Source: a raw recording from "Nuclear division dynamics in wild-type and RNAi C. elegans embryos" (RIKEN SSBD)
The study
A collection of 3D time-lapse recordings of early C. elegans embryos, either wild type or with one gene silenced by RNAi, made to measure nuclear division dynamics.

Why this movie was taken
It is one recording of many, one of three listed here for RNAi of pcf-11 (R144.2), alongside wild-type (N2) recordings; it was not chosen for what it shows and may be uneventful. Imaging is label-free DIC: there are no fluorescent markers, and grey levels show optical relief, not the amount of any molecule. The six panels are six focal planes of the same embryo at the same time, 3.5 µm apart, in reading order, so a nucleus can pass from one panel to the next, and one object may appear in neighbouring panels. There are 179 frames, 40 s apart, from 0 to 118.7 min; time since fertilisation is not recorded. The RNAi was done before filming; no treatment during filming is stated. Anterior is not marked. The stated scale is 0.158 µm per pixel, but frames were shrunk, so it may not apply to the displayed pixels. Each frame was divided by its median brightness, so overall brightness changes over time cannot be interpreted. Thirty frames are missing and appear black; they are not biological events.

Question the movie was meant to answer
When and where do nuclei divide in an early embryo with pcf-11 silenced, and does this differ from wild type?

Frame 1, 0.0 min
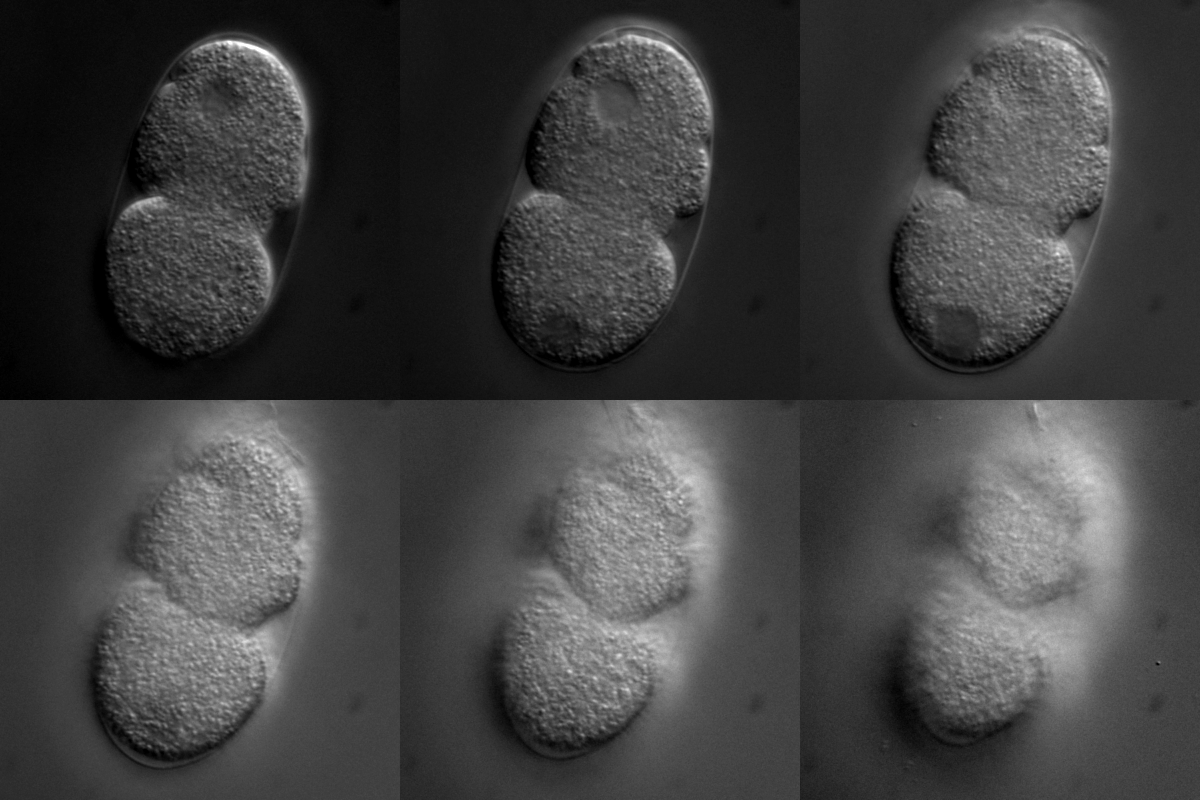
This is a one-cell C. elegans embryo inside its eggshell, most likely at pseudocleavage. Normally the sperm-derived centrosomes cue polarity, and actomyosin and the anterior PAR proteins flow away from the sperm end. That leaves a contractile, ruffling anterior cortex and a smooth posterior one. The pronuclei then meet, a spindle forms, and unequal division yields a larger AB and a smaller P1, followed by rapid, asynchronous cleavages.

PCF-11 is a conserved mRNA 3′-end processing and transcription termination factor. Early divisions run largely on maternal products, so its depletion could act through mRNAs made in the mother's germline, or later as zygotic transcription begins. The recording asks whether the timing or position of nuclear division changes.

Two smooth pronuclei, which exclude yolk granules, sit near opposite poles. The upper half has notched, ruffled edges while the lower is smooth, so the upper pole is probably anterior, with the oocyte pronucleus there and the sperm pronucleus opposite. The deep waist still has granular cytoplasm running through it in the upper planes, which fits a pseudocleavage furrow. Late first cytokinesis is the alternative; if this is pseudocleavage, the furrow should relax and the pronuclei should meet.

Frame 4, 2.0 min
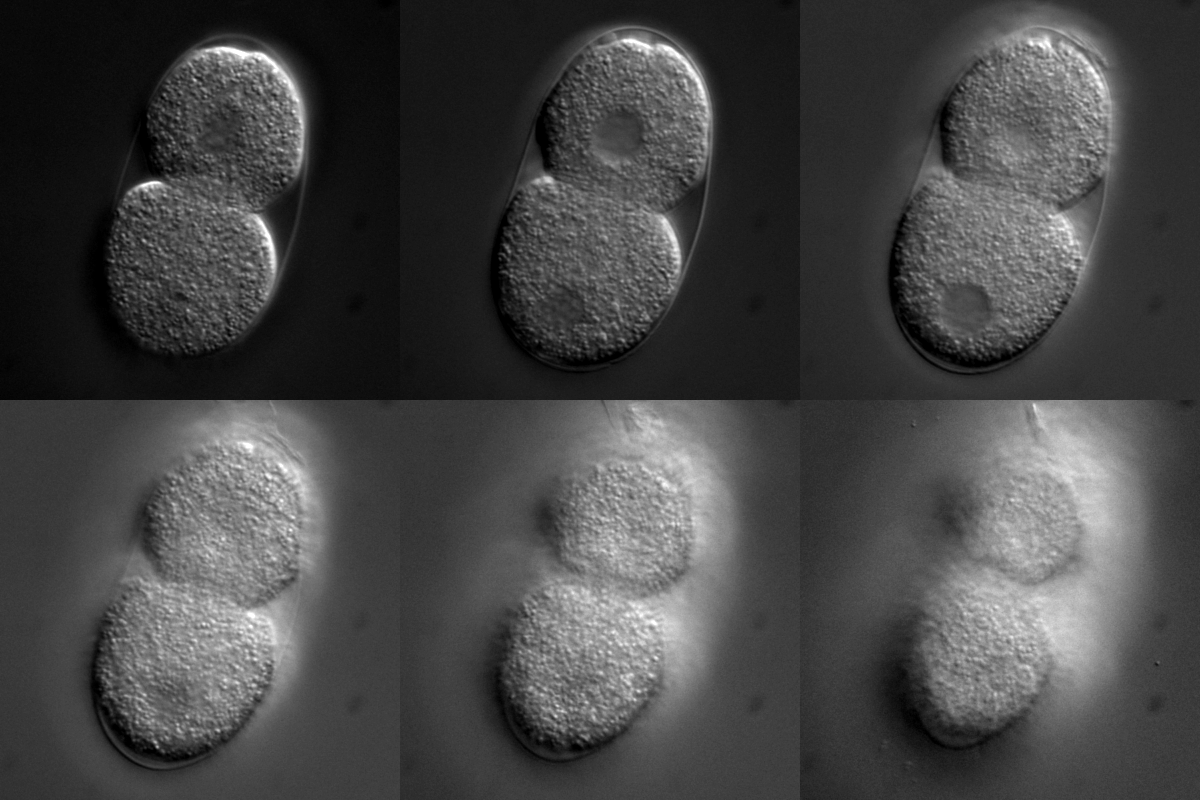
The two pronuclei are starting toward each other while the actomyosin cortex keeps contracting, which favours pseudocleavage. The oocyte pronucleus leaves the presumed anterior pole and heads for the waist in lengthening steps. In other embryos, dynein draws it along sperm-aster microtubules, and it speeds up as it nears the centrosomes. The presumed sperm pronucleus moves only a short way off its pole, as expected if its growing asters begin to centre it. No asters can be resolved here.

The anterior cortex loses most of its side ruffles within the first 40 s, keeping a few dents. The anterior half then becomes smaller and rounder as the waist narrows and shifts toward that pole. Probably the contractile anterior domain is shrinking and squeezing cytoplasm posteriorly.

The furrow has not relaxed, so late cytokinesis, with daughter nuclei re-centring, is not excluded. A pronucleus crossing the waist would settle it.

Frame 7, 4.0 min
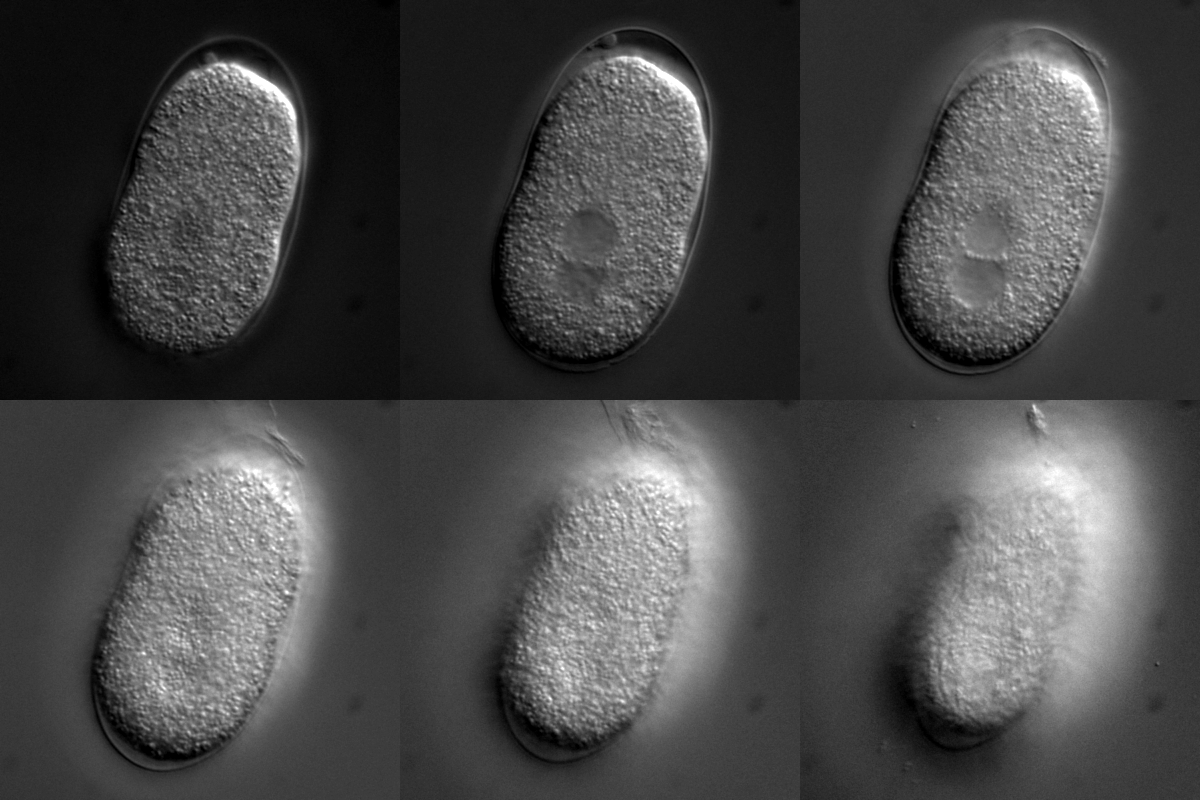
The oocyte pronucleus has crossed the waist and met the sperm pronucleus in the posterior half, so this was pseudocleavage and late cytokinesis is ruled out. It covers ground slowly at first, reaches the opening waist by 3.3 min, then makes its longest run in the last 40 s. The sperm pronucleus shifts only a little. In wild-type embryos this late acceleration reflects dynein hauling the oocyte pronucleus along sperm-aster microtubules, so that transport is probably working here despite pcf-11 RNAi.

The furrow relaxes over the same two minutes, leaving a shallow dent on one side, presumably as cortical actomyosin tension falls; the pronucleus therefore passes as the neck widens, and its fast run is not blocked by the furrow. The anterior end pulls back from the eggshell, and a small body in that gap is probably a polar body, which supports the anterior assignment.

Both pronuclei still have smooth outlines, so their envelopes appear intact. The joined pair should next move toward the centre and rotate before spindle assembly.

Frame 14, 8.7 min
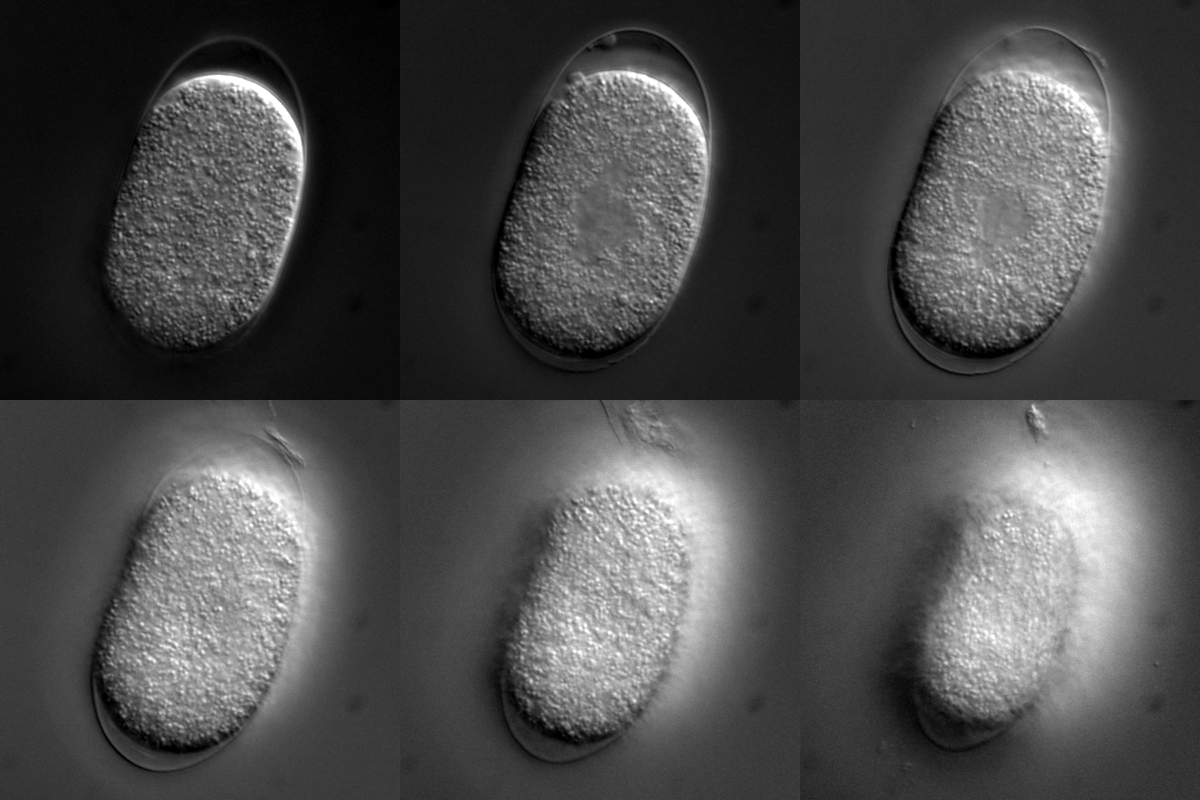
The zygote has centred and turned its paired pronuclei, and by now has probably broken down their envelopes and begun building the first spindle. Between 4.0 and 5.3 min the pronuclei press together along a flattened interface and move up from the posterior half. By 7.3 min they lie near the cell's middle, the dividing line between them is hard to see, and the pair is tilted off its earlier lengthwise alignment. This fits rotation of the nucleus-centrosome complex, which dynein pulling on astral microtubules drives in wild type, bringing the centrosomes onto the long axis.

By 8.7 min the smooth nuclear outline has given way to a ragged, yolk-poor area, slightly lengthened along the anterior-posterior axis. Envelope breakdown thus falls between 7.3 and 8.7 min; missing frames prevent closer timing. Neither chromosomes nor a clear spindle can be resolved.

The pseudocleavage dent has gone and the cell has rounded, pulling farther from the anterior eggshell, probably as mitotic cortical tension rises. Nothing here points to a pcf-11 defect.

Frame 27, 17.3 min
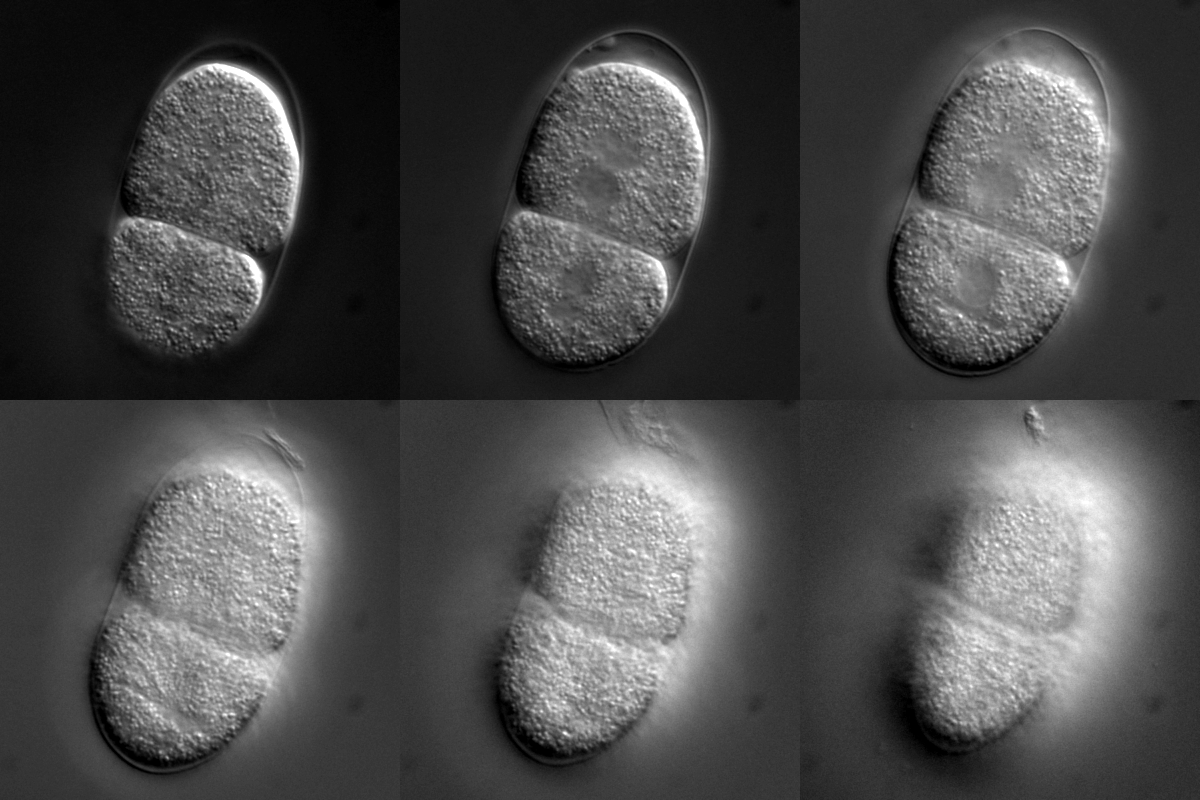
The zygote has completed its first mitosis and divided unequally, leaving a larger anterior AB and a smaller posterior P1. By 11.3 min yolk-poor poles lie apart along the long axis with a clearer strip between them, fitting a spindle at late metaphase or early anaphase with enlarged asters. In wild type, stronger posterior cortical pulling through GPR-1/2, LIN-5 and dynein displaces the spindle; the off-centre cut suggests this works here too.

Furrow ingression begins between 12.0 and 12.7 min; by 13.3 min deep notches still leave cytoplasm connected. A boundary spans the cell by 14.7 min, although final abscission cannot be resolved.

Daughter nuclei start to re-form almost as soon as the boundary is complete, AB's by 14.7 min and P1's by about 15.3 min, and become clearer by 17.3 min, on the side of each cell facing the new boundary. The curved yolk-poor band behind P1's nucleus is probably the flattened posterior centrosome region, stretched by cortical pulling. Both cells now fill the eggshell more fully. No pcf-11 defect is evident; the next test is whether AB divides before P1.

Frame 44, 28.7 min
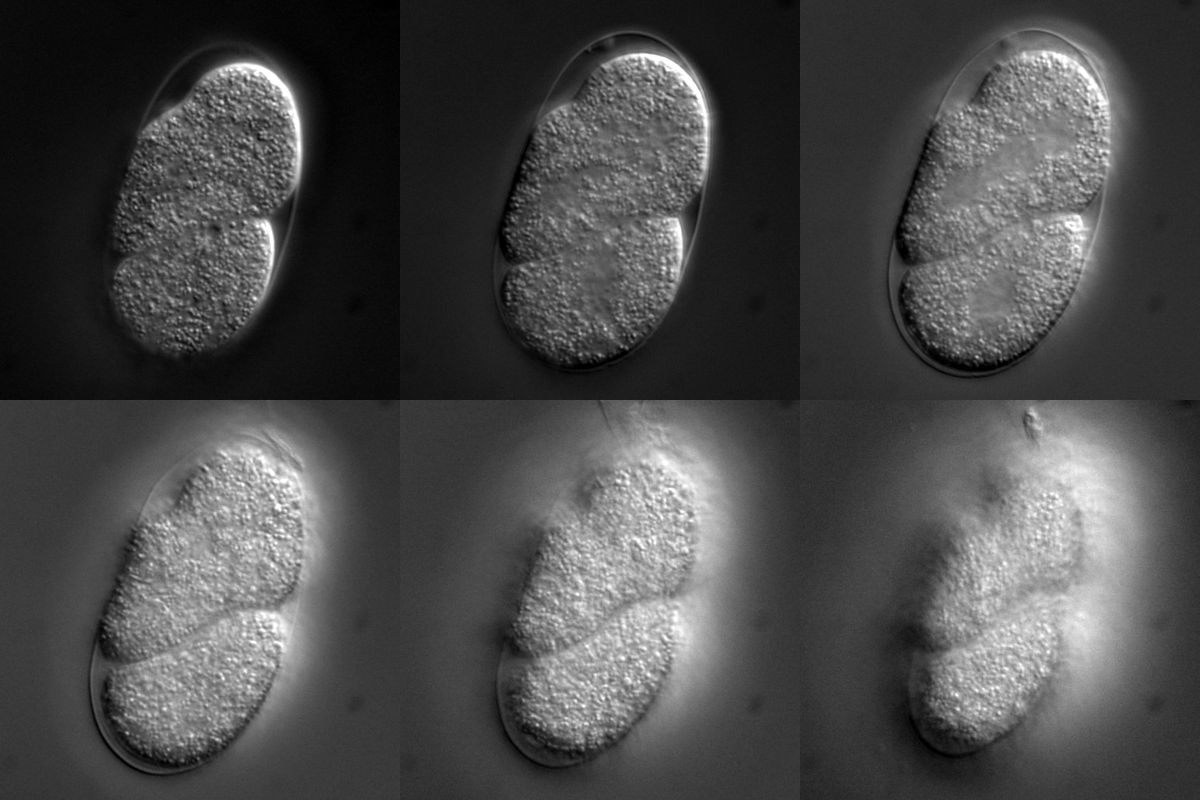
AB has entered mitosis ahead of P1, answering the question left at 17.3 min. Both nuclei first move toward their cell centres and enlarge through interphase. AB's nucleus is still large and clear at 24.7 min but reduced to a ragged, yolk-poor patch by 26.7 min, so its envelope breaks down in between. P1's nucleus is still intact then and loses its outline only by 28.7 min. In wild type this lag reflects AB's larger size and greater supply of PLK-1 and CDC-25, plus stronger checkpoint delay in P1.

AB rounds and bulges into P1 by 24.7 min, probably through rising cortical tension. By 28.7 min it has lengthened obliquely, with a yolk-poor strip along its new axis and an indentation on its anterior side, fitting anaphase and early furrowing. The eggshell probably forces this skew, driving one end posteriorly and tilting the AB–P1 boundary. P1's spindle axis is unclear. The division order looks normal despite pcf-11 RNAi.

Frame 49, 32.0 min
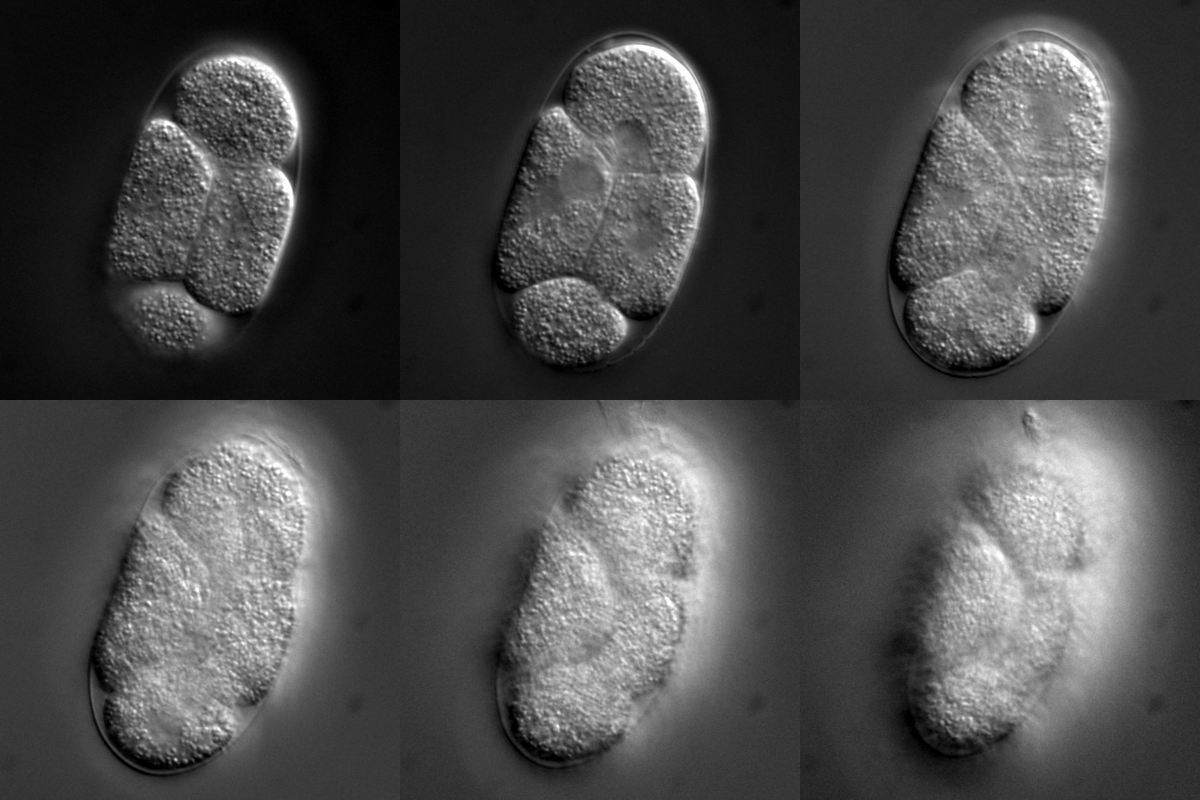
AB and then P1 complete cytokinesis, so the embryo reaches four cells in a rhomboid arrangement. AB's furrow cuts in sharply by 29.3 min, and a boundary separates ABa from ABp by 30.0 min. P1's yolk-poor spindle region lengthens along its long axis, then furrows notch both sides at 31.3 min and a boundary separates EMS from the smaller posterior P2 by 32.0 min. This furrow lag of about two minutes preserves the earlier mitotic order, and P1's unequal cut suggests posterior spindle pulling again works despite pcf-11 RNAi.

ABp lies beside EMS and touches P2, marking the presumed dorsal side, with EMS ventral. In wild type these contacts let P2 signal to ABp through APX-1/GLP-1 Notch and to EMS through MOM-2/Wnt; neither signal is visible here.

ABa and ABp re-form clear nuclei beside their shared boundary between 30.7 and 32.0 min. EMS has a yolk-poor patch, but its nucleus and P2's remain unclear, fitting their later exit from mitosis.

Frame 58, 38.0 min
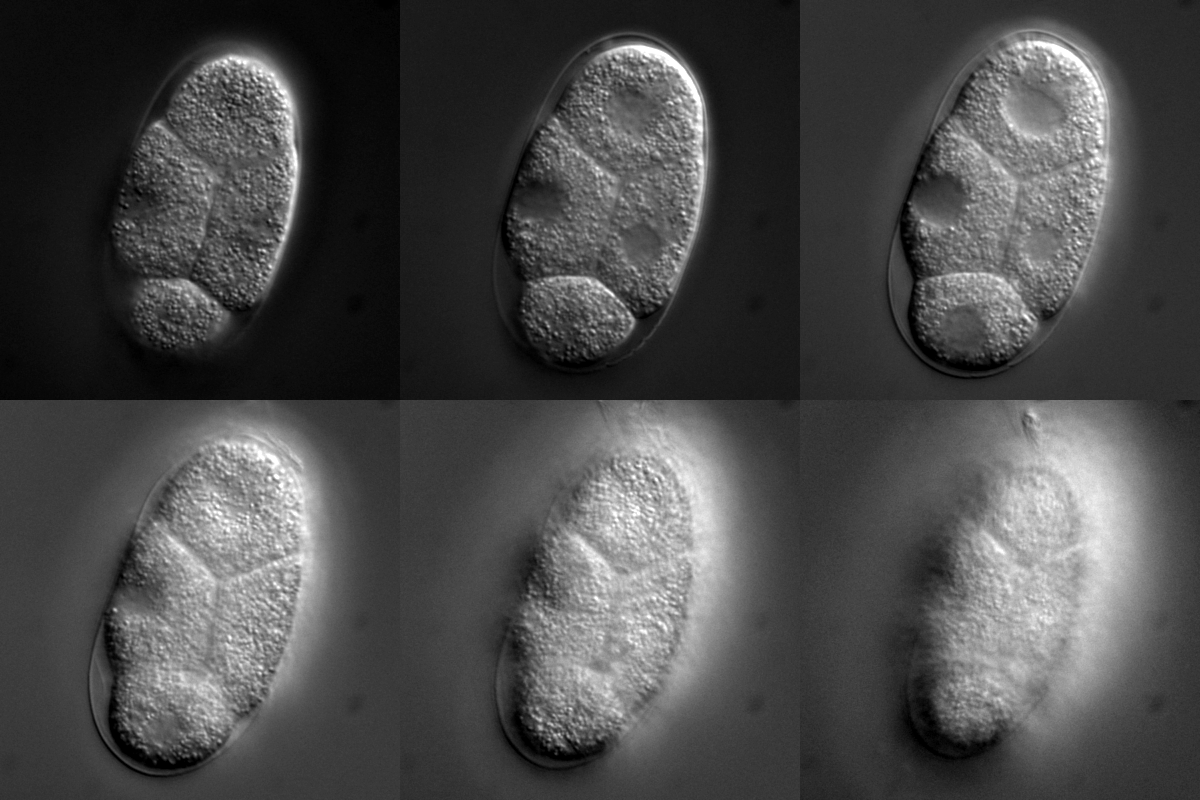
The four cells have left mitosis and entered interphase, rebuilding and enlarging their nuclei. ABa and ABp begin with nuclei beside their shared boundary. ABa's nucleus then moves to mid-cell, while ABp's passes the middle and lies close to the outer, presumed dorsal surface by 36.0 min, where it stays through 38.0 min; its distance from that surface falls by about a third between 34.0 and 36.0 min. Dynein acting on centrosomal microtubules probably drives this movement; why ABp's nucleus goes so far is unclear. EMS and P2 become readable later, with nuclei visible by 34.7 min and rounder by 38.0 min. EMS's re-forms near P2 and shifts toward its own centre, preserving the AB-before-P1 lag.

The deep cleft between ABa and EMS fills in by 36.0 min, and ABa, ABp and EMS flatten along straight contacts that meet at a three-way junction. This probably reflects falling cortical tension after cytokinesis plus cadherin adhesion. ABp and P2 meanwhile leave a wider gap from the eggshell on the dorsal-posterior side.

All nuclei look intact, so no third-round mitosis is evident, and no pcf-11 defect either.

